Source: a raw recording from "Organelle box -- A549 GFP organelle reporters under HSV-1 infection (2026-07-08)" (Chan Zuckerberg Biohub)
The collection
Live A549 human lung adenocarcinoma cells, each well carrying one GFP-tagged organelle marker, are left uninfected or given mCherry-tagged herpes simplex virus 1 (HSV-1) at MOI 3 and imaged on a spinning-disk confocal. For this marker there are 32 infected fields (wells B2, C2) and 18 uninfected fields (wells A2, D2).

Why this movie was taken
It is one infected field, from well C2, not chosen for what it shows. Four panels of the same field: top left, GFP-tagged TOMM20 (mitochondrial outer membrane), a maximum projection that may not span the cells' whole depth; top right, label-free phase; bottom left, the virus's mCherry, which fills infected cells; bottom right, Hoechst (DNA). The last three are single planes. Seven frames, at 0, 3, 6, 9, 12, 15 and 18 h after virus was added; 0.351 µm per pixel. Cells can move, divide or detach unseen between frames. Fluorescence is shown with gamma 0.7 and fixed contrast, and the brightest parts can saturate; bleaching, drift and focus are not corrected.

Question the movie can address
Do the mitochondrial marker, cell shape, nuclear stain and viral signal change over 18 h after virus is added, and if so when and in which cells?

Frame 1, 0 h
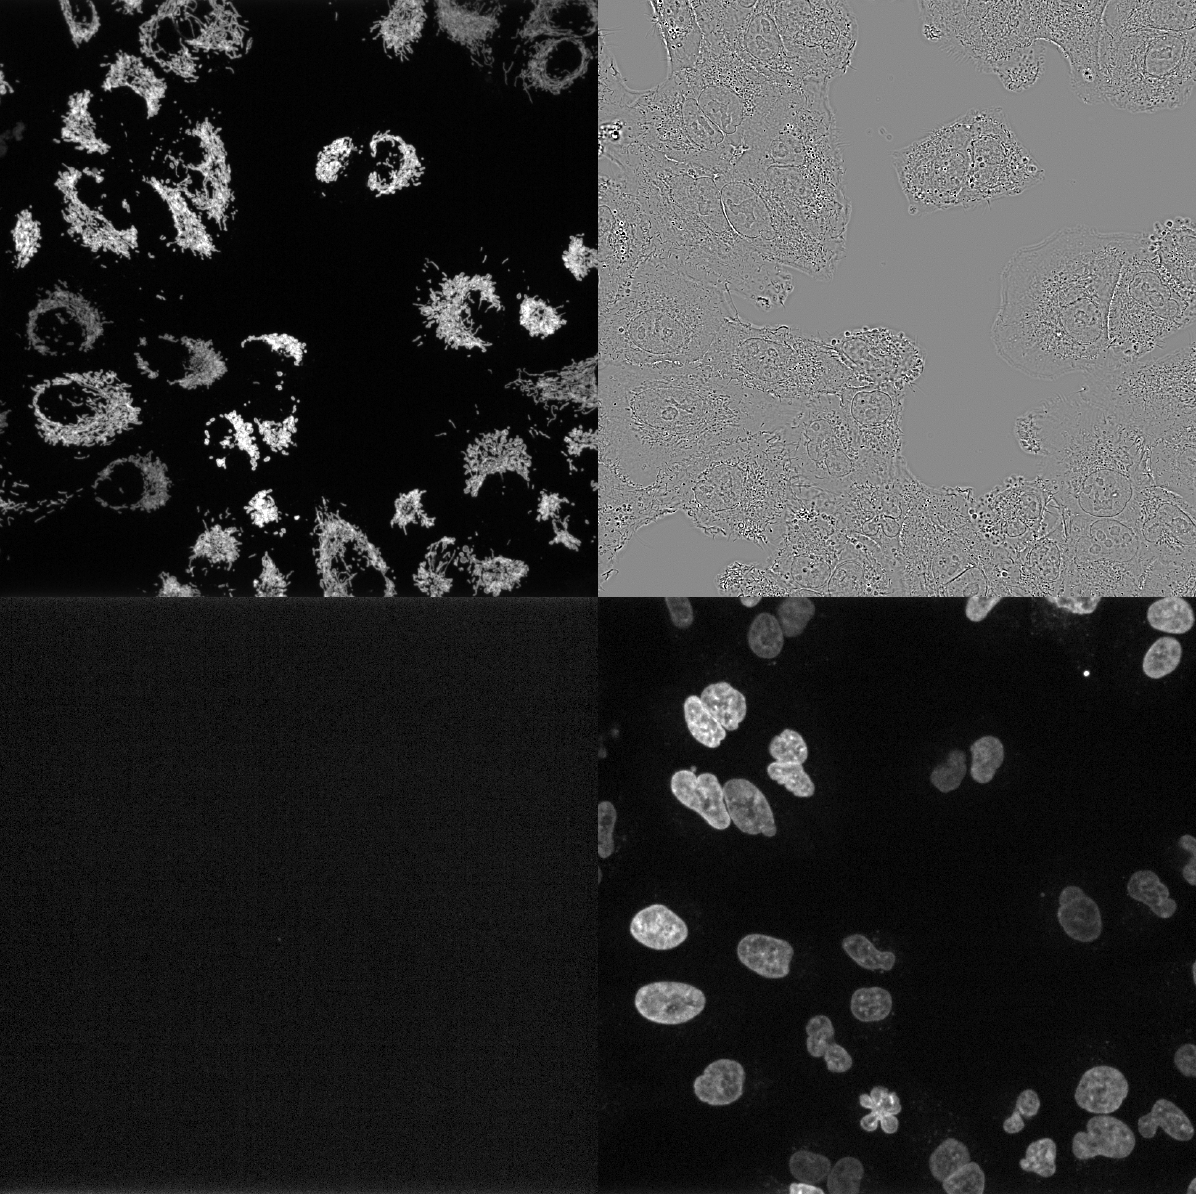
A549 cells are flat, adherent lung epithelial tumour cells whose mitochondria normally form a dynamic network, balanced between fusion and fission and carried along microtubules. TOMM20 is part of the import complex on the mitochondrial outer membrane, so its GFP tag outlines that network. HSV-1 enters by membrane fusion, and its capsids travel to the nucleus, where the viral DNA is transcribed and copied. In other work, infection marginates host chromatin, rounds cells and redistributes mitochondria. The movie asks whether and when that happens here, using mCherry to show which cells are expressing viral genes.

At 0 h the cells are in their starting state. None has detectable mCherry, as expected before the virus has had time to express its genes; this does not tell us which cells have taken up virus. The cells lie spread in islands with thin margins and open substrate between them. Most hold threadlike mitochondria in rings or crescents around the nucleus, with a few strands reaching outward. Some cells, notably a small group at the island edge, already have compact, rounded mitochondria, and TOMM20 level varies between cells. Most nuclei are oval with textured chromatin, but several are lobed and one is flower-shaped. These irregularities predate any viral expression, so they cannot later be credited to infection by themselves.

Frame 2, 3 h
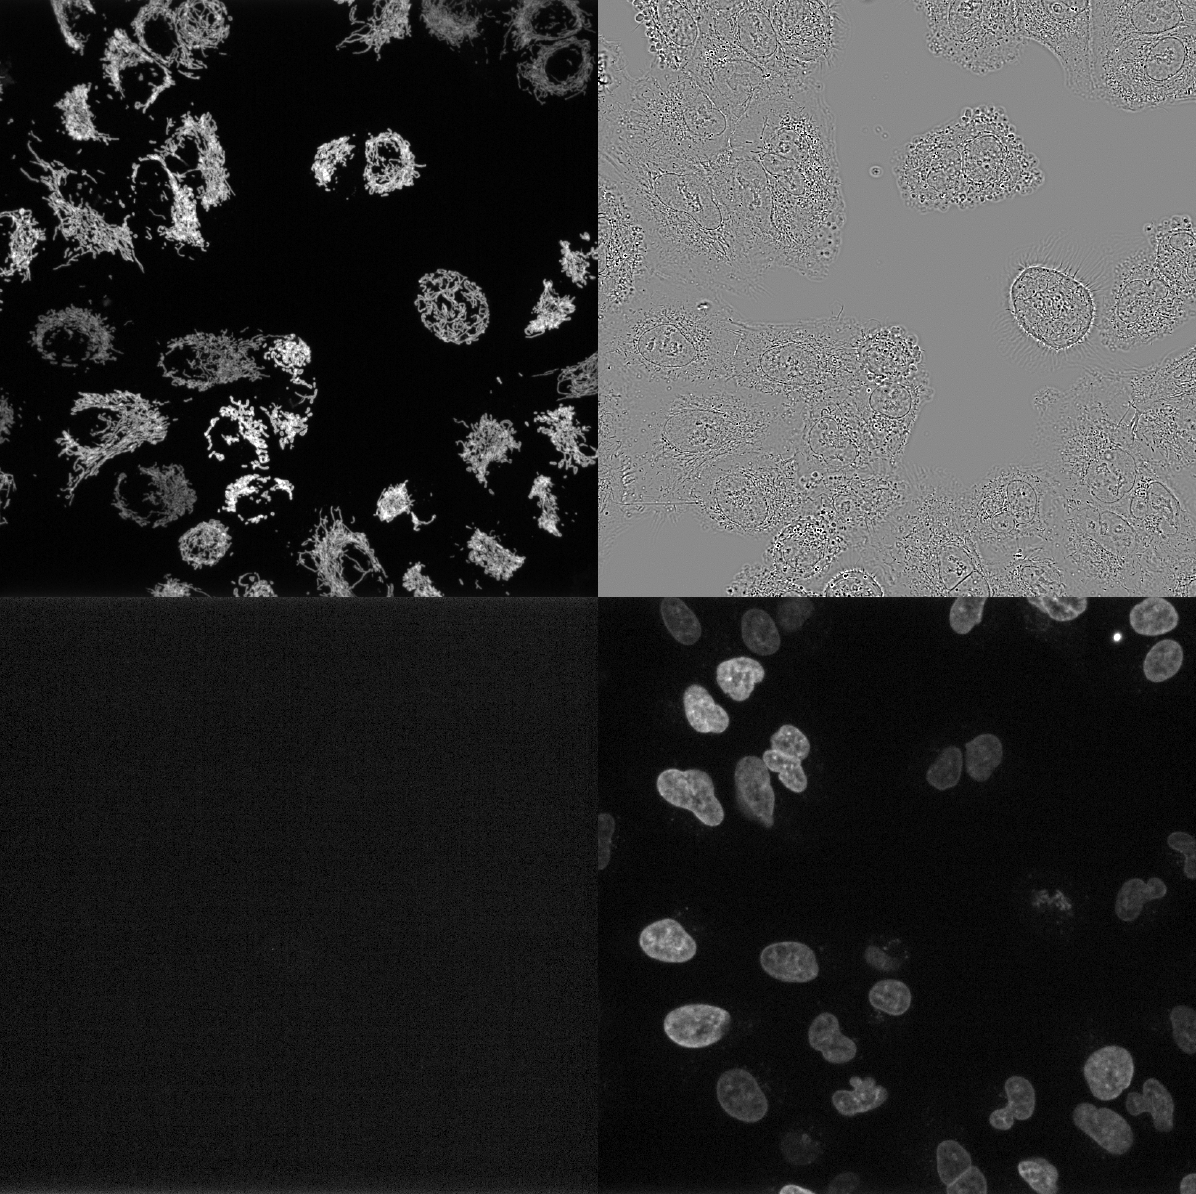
Viral gene expression may just be starting in one cell: the upper member of the high-TOMM20 island-edge group shows a cell-shaped trace of mCherry, barely above background. No other cell has a detectable signal. The clearest shape change is best explained by division. The broad, flat cell beside the open substrate has rounded up, leaving radiating retraction fibres where its margin was attached. Its smooth nuclear outline has given way to a ragged cluster of chromatin, which fits prometaphase. Its mitochondria, formerly a perinuclear crescent, now spread through the rounded body, still as threads rather than fragments. Rounding alone is therefore not a sign of viral damage here.

In many other cells mitochondria have become longer, more separate threads; connected pieces across the field lengthen from a mean of about 6.7 to 8.4 µm. Three uninfected fields show no consistent change over the same interval, so recovery from imaging alone is a weaker explanation and an early response to the virus becomes plausible, although differences in how the wells were handled are not excluded. The bright island-edge group is also partly more tubular, so its compact mitochondria were not a fixed, terminal state. Most nuclei keep textured chromatin without clear margination.

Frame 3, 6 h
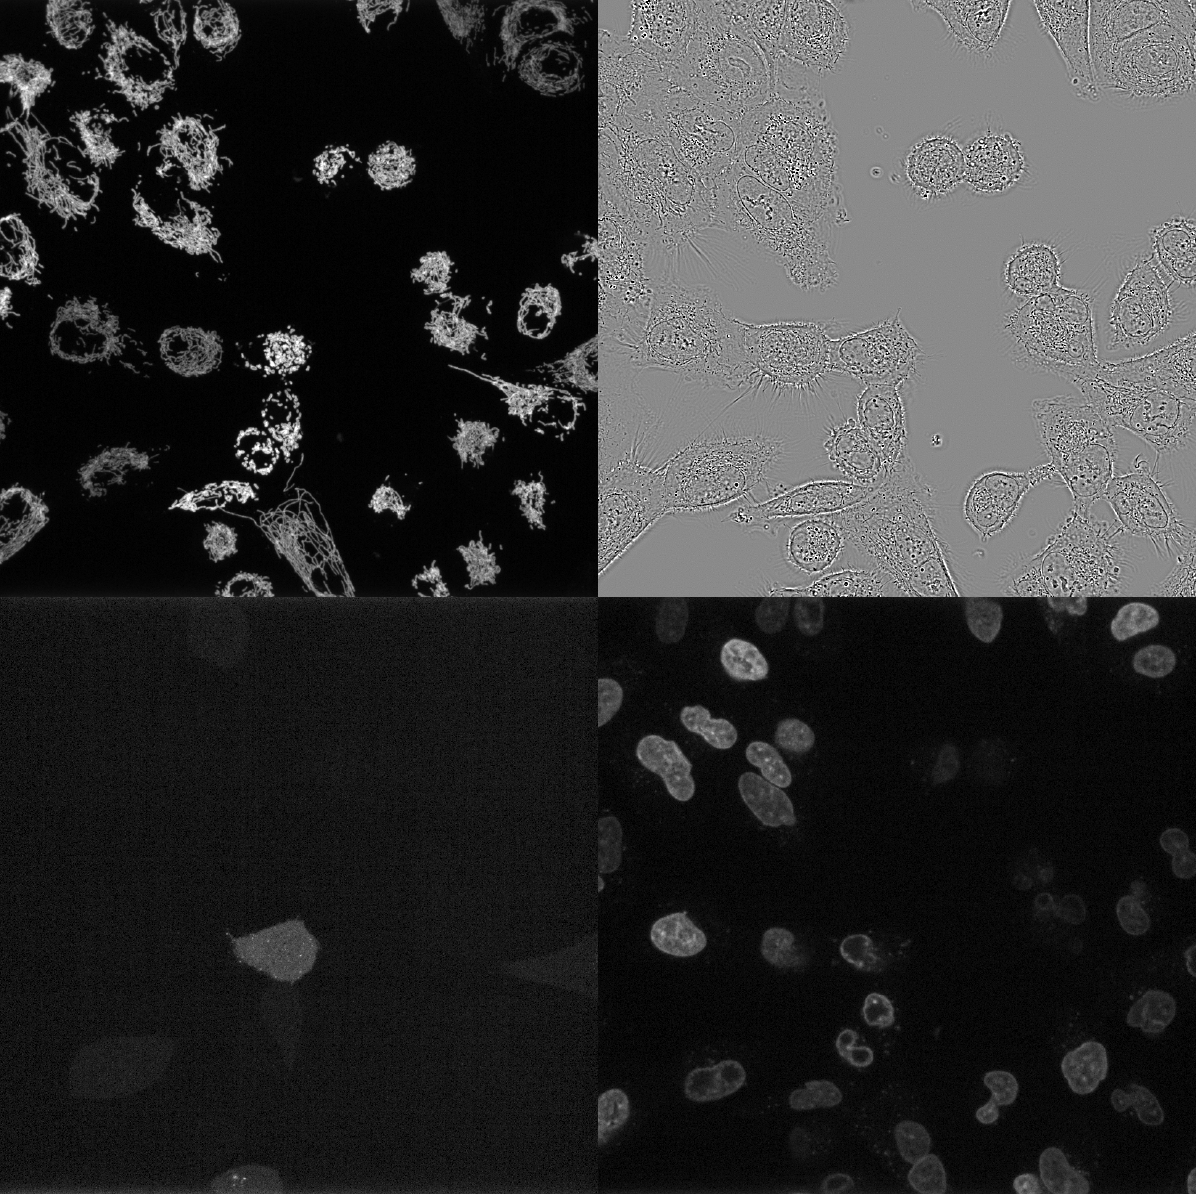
Viral gene expression is now plain in one cell, the upper member of the high-TOMM20 island-edge group, whose mCherry has risen about 30-fold. A few others, including the neighbour just below it, are faint. Several nuclei in and near this group have lost their chromatin texture, leaving a bright rim around dark, rounded spaces. Growing viral replication compartments, known to push host chromatin outward [PMC6832731], probably explain this. One such nucleus belongs to a cell without clear mCherry, so the reporter may lag.

Mitochondria diverge. In most other cells they are longer still, averaging about 9.6 µm per connected piece, a lengthening absent from uninfected fields and in line with early HSV-1 infection in fibroblasts [PMC11045090]. The island-edge group instead breaks into grains, suggesting fission now exceeds fusion there; because its mitochondria were compact at the start, the virus may not be the sole cause.

Islands loosen as many cells retract, whereas uninfected cells keep spreading over the same hours. The isolated pair rounds up: one member has granular mitochondria and a bare trace of mCherry, the other a packed ball of threads, and neither has condensed chromosomes. The mitotic cell has apparently divided; several small nuclear bodies there hint at faulty segregation.

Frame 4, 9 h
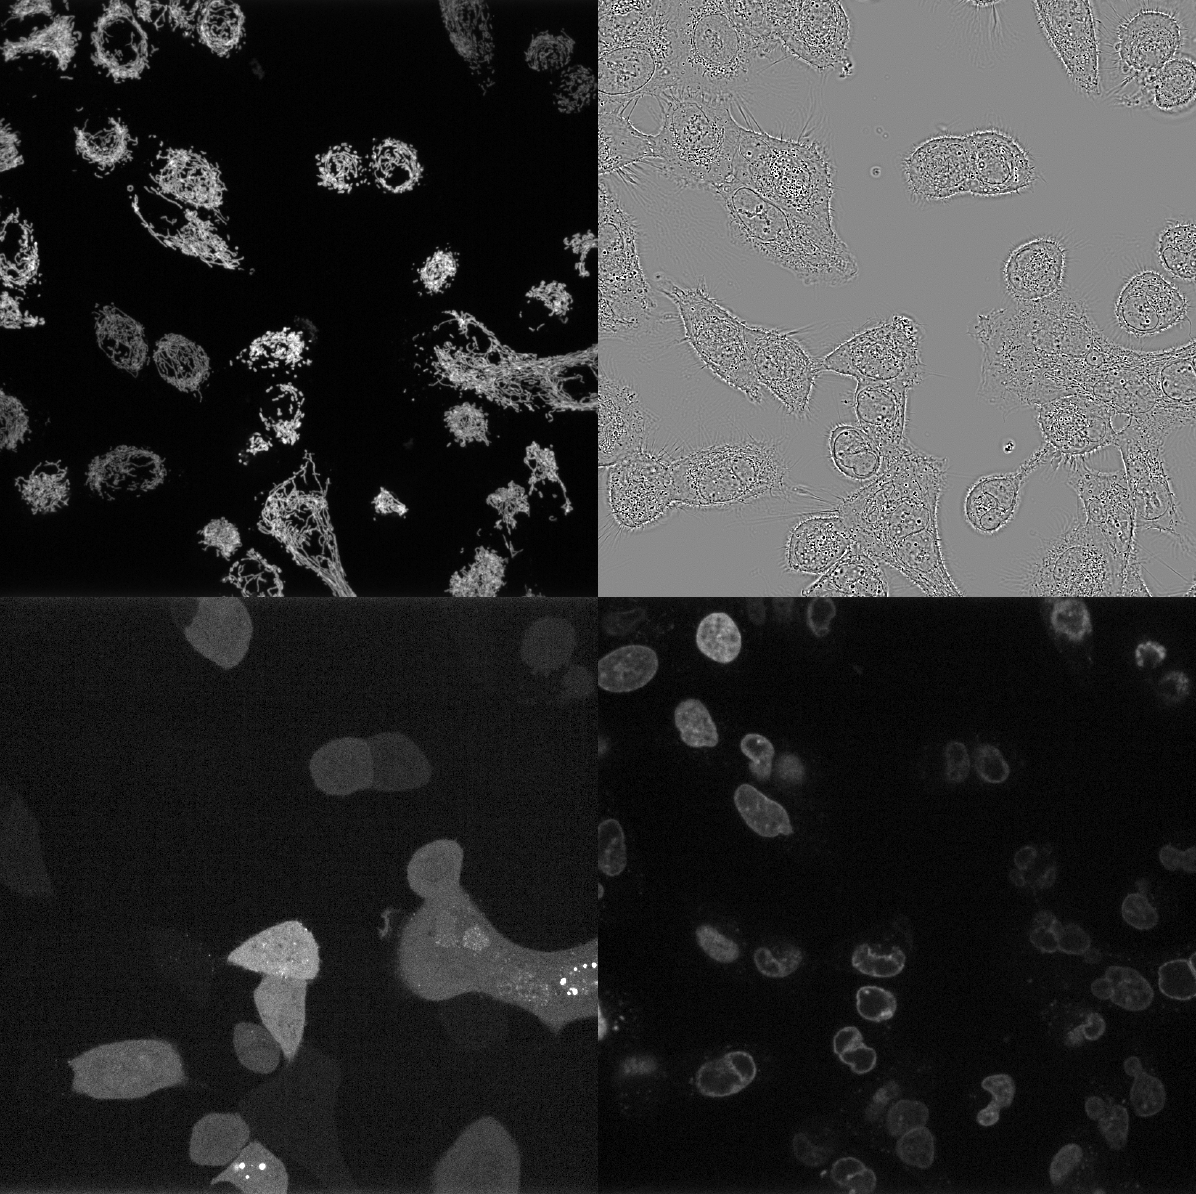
Viral gene expression now spreads through much of the field: the original cell's neighbour has reached over half its mCherry, and both cells of the isolated pair are positive. Early infection thus probably contributed to the pair's rounding at 6 h, yet these cells have since flattened slightly and show some mitochondrial threads, so their change was not a one-way step.

Many more nuclei show a chromatin rim around dark spaces, consistent with growing replication compartments. One belongs to a cell with barely detectable mCherry, and one lobed nucleus in the upper-left island has a clear dark space while its cell has no detectable mCherry, again suggesting that the reporter lags. The island's other nuclei mostly stay textured.

Cells also appear to merge. The spindle-shaped, high-TOMM20 member of the island-edge group is gone as a separate cell, and the adjoining binucleate cell now holds a third, lobed nucleus and brighter mitochondria; its total TOMM20 is close to the sum of the two cells at 6 h. Fusion fits, although its mCherry is still faint. The lower presumed daughter of the mitotic cell has respread against its neighbour, with continuous mCherry and mitochondria and with mCherry grains over the nuclei; fusion is possible there too, but overlap would look similar.

Mitochondria respond unevenly: the remaining island-edge group stays granular, whereas other mCherry cells retain long threads.

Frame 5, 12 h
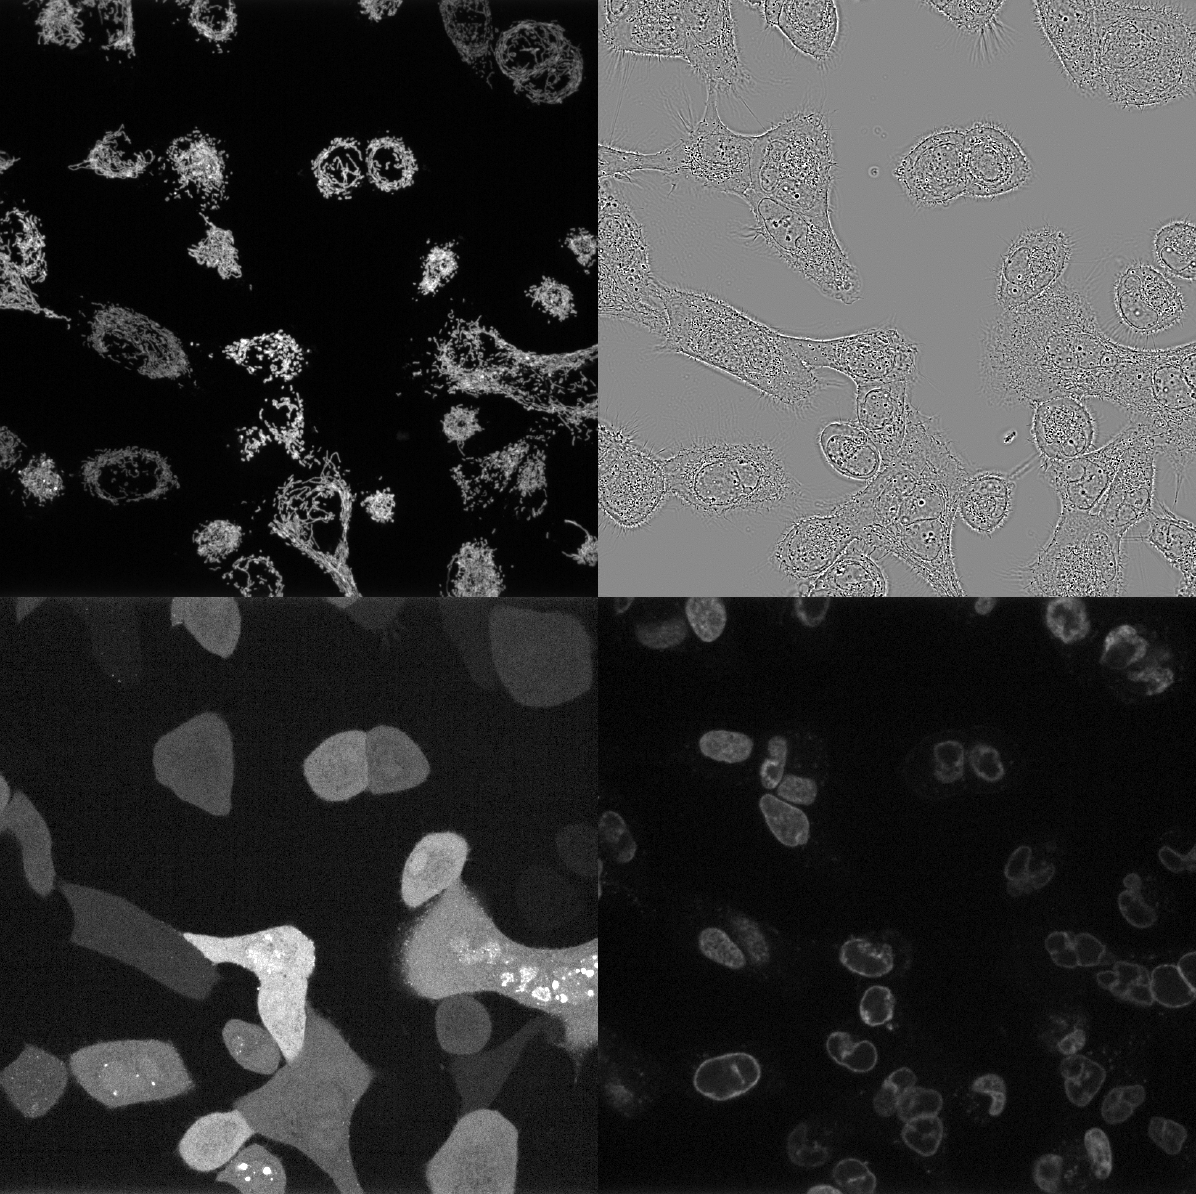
Viral expression keeps rising and reaches new cells. The broad multinucleate cell below the island-edge group was barely positive at 9 h and is now clearly mCherry-positive, and part of the upper-left island has switched on. The upper-left cell below it remains negative with a textured nucleus, yet its mitochondria have drawn into a clump, so this change does not require detectable reporter.

Cell fusion now looks more likely. Two neighbours at mid-left, each with its own mitochondrial network and unequal mCherry at 9 h, now form one elongated body with even mCherry, pooled mitochondria and adjacent nuclei. HSV-1 glycoproteins can drive such merging, though overlap is not excluded. At upper right, two cells that were separate, each with its own nucleus, from 0 h and mCherry-positive when rounded at 9 h have respread as one binucleate cell with even mCherry; their separate history makes fusion likelier than failed cytokinesis. The isolated pair keeps a boundary and unequal mCherry, so contact alone does not cause fusion.

The former mitotic cell's daughter remains continuous with its neighbour, their nuclei gathered in a row. The bright mCherry bodies there lie largely within the nuclear outlines, filling the chromatin-poor spaces inside the Hoechst rims, which points to accumulation in viral nuclear compartments rather than to lysosomes.

Long mitochondria persist in several positive cells, although the field is shifting back toward shorter pieces; the island-edge group stays granular.

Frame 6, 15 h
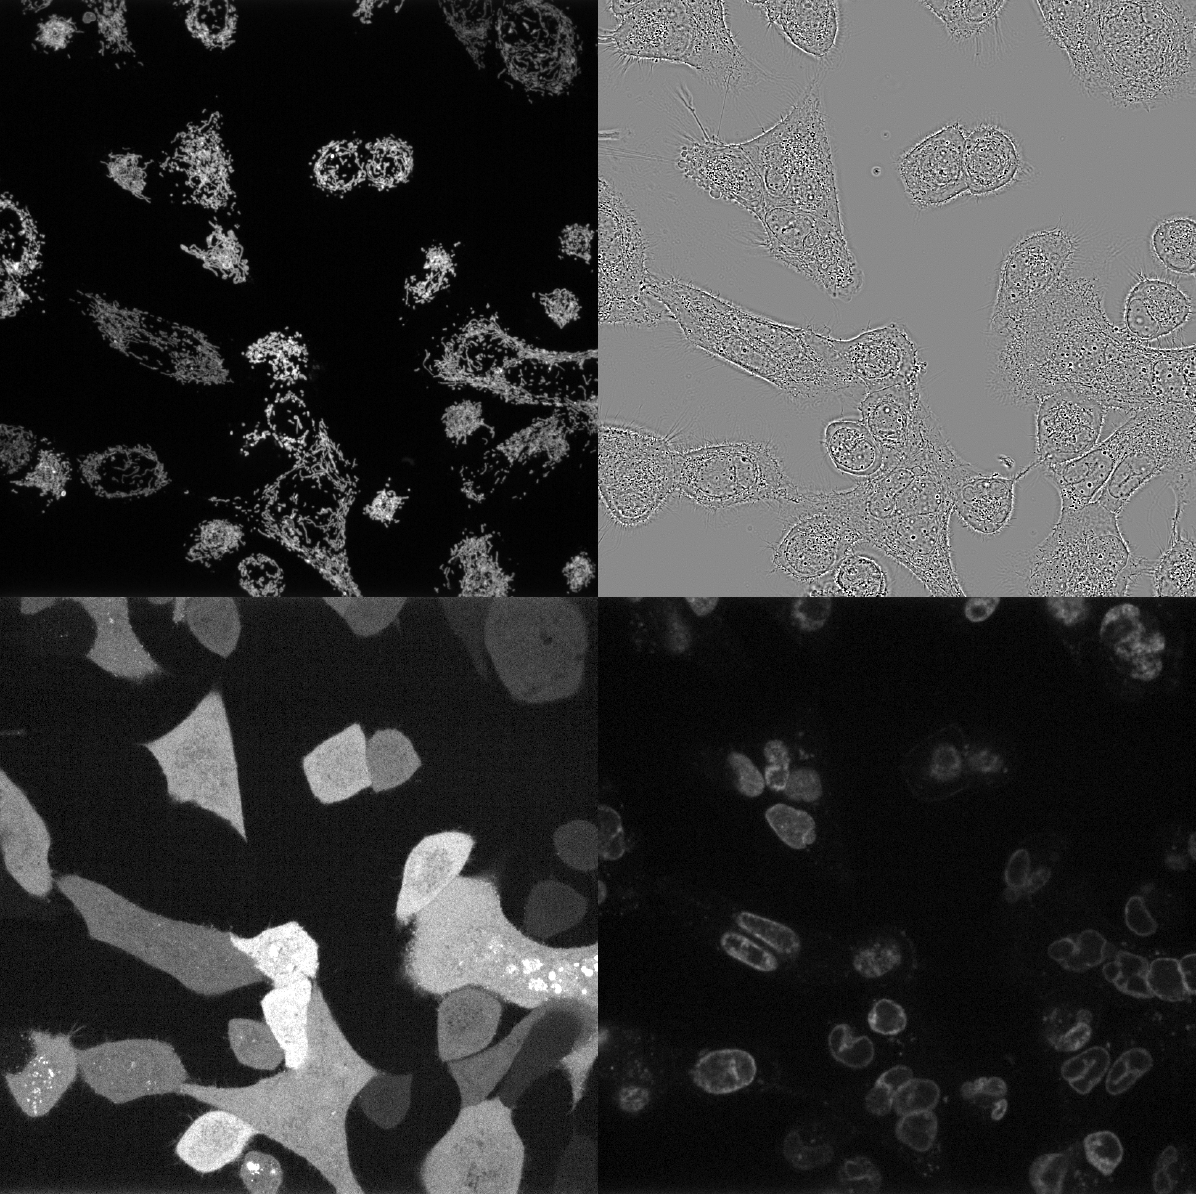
Viral expression is still rising in most cells, but on separate clocks: in many early-positive cells the rise has slowed, while several late starters accelerate. The upper-left island's positive cell brightens more than threefold and stretches into a triangle, while its left and lower neighbours remain without clear mCherry. The left one has lost its outlying threads to a compact clump, a second case of clustering without reporter; early infection or retraction could cause it.

The elongated mid-left body still supports fusion: its mCherry stays even, and both nuclei now have bright rims around dark interiors, as expected if replication compartments grow in both. One of these nuclei already held dark spaces at 9 h, while the other was textured until 12 h, so they may not have changed in step. At upper right, the two mitochondrial rings have become one broad network around clustered nuclei, again fitting one shared cell. The two brightest island-edge cells, however, show a clear boundary as the upper one rounds, and the isolated pair stays unequal, so neither pair appears fused.

The broad multinucleate cell's long mitochondria are now shorter pieces, probably from increased fission, yet it remains well spread.

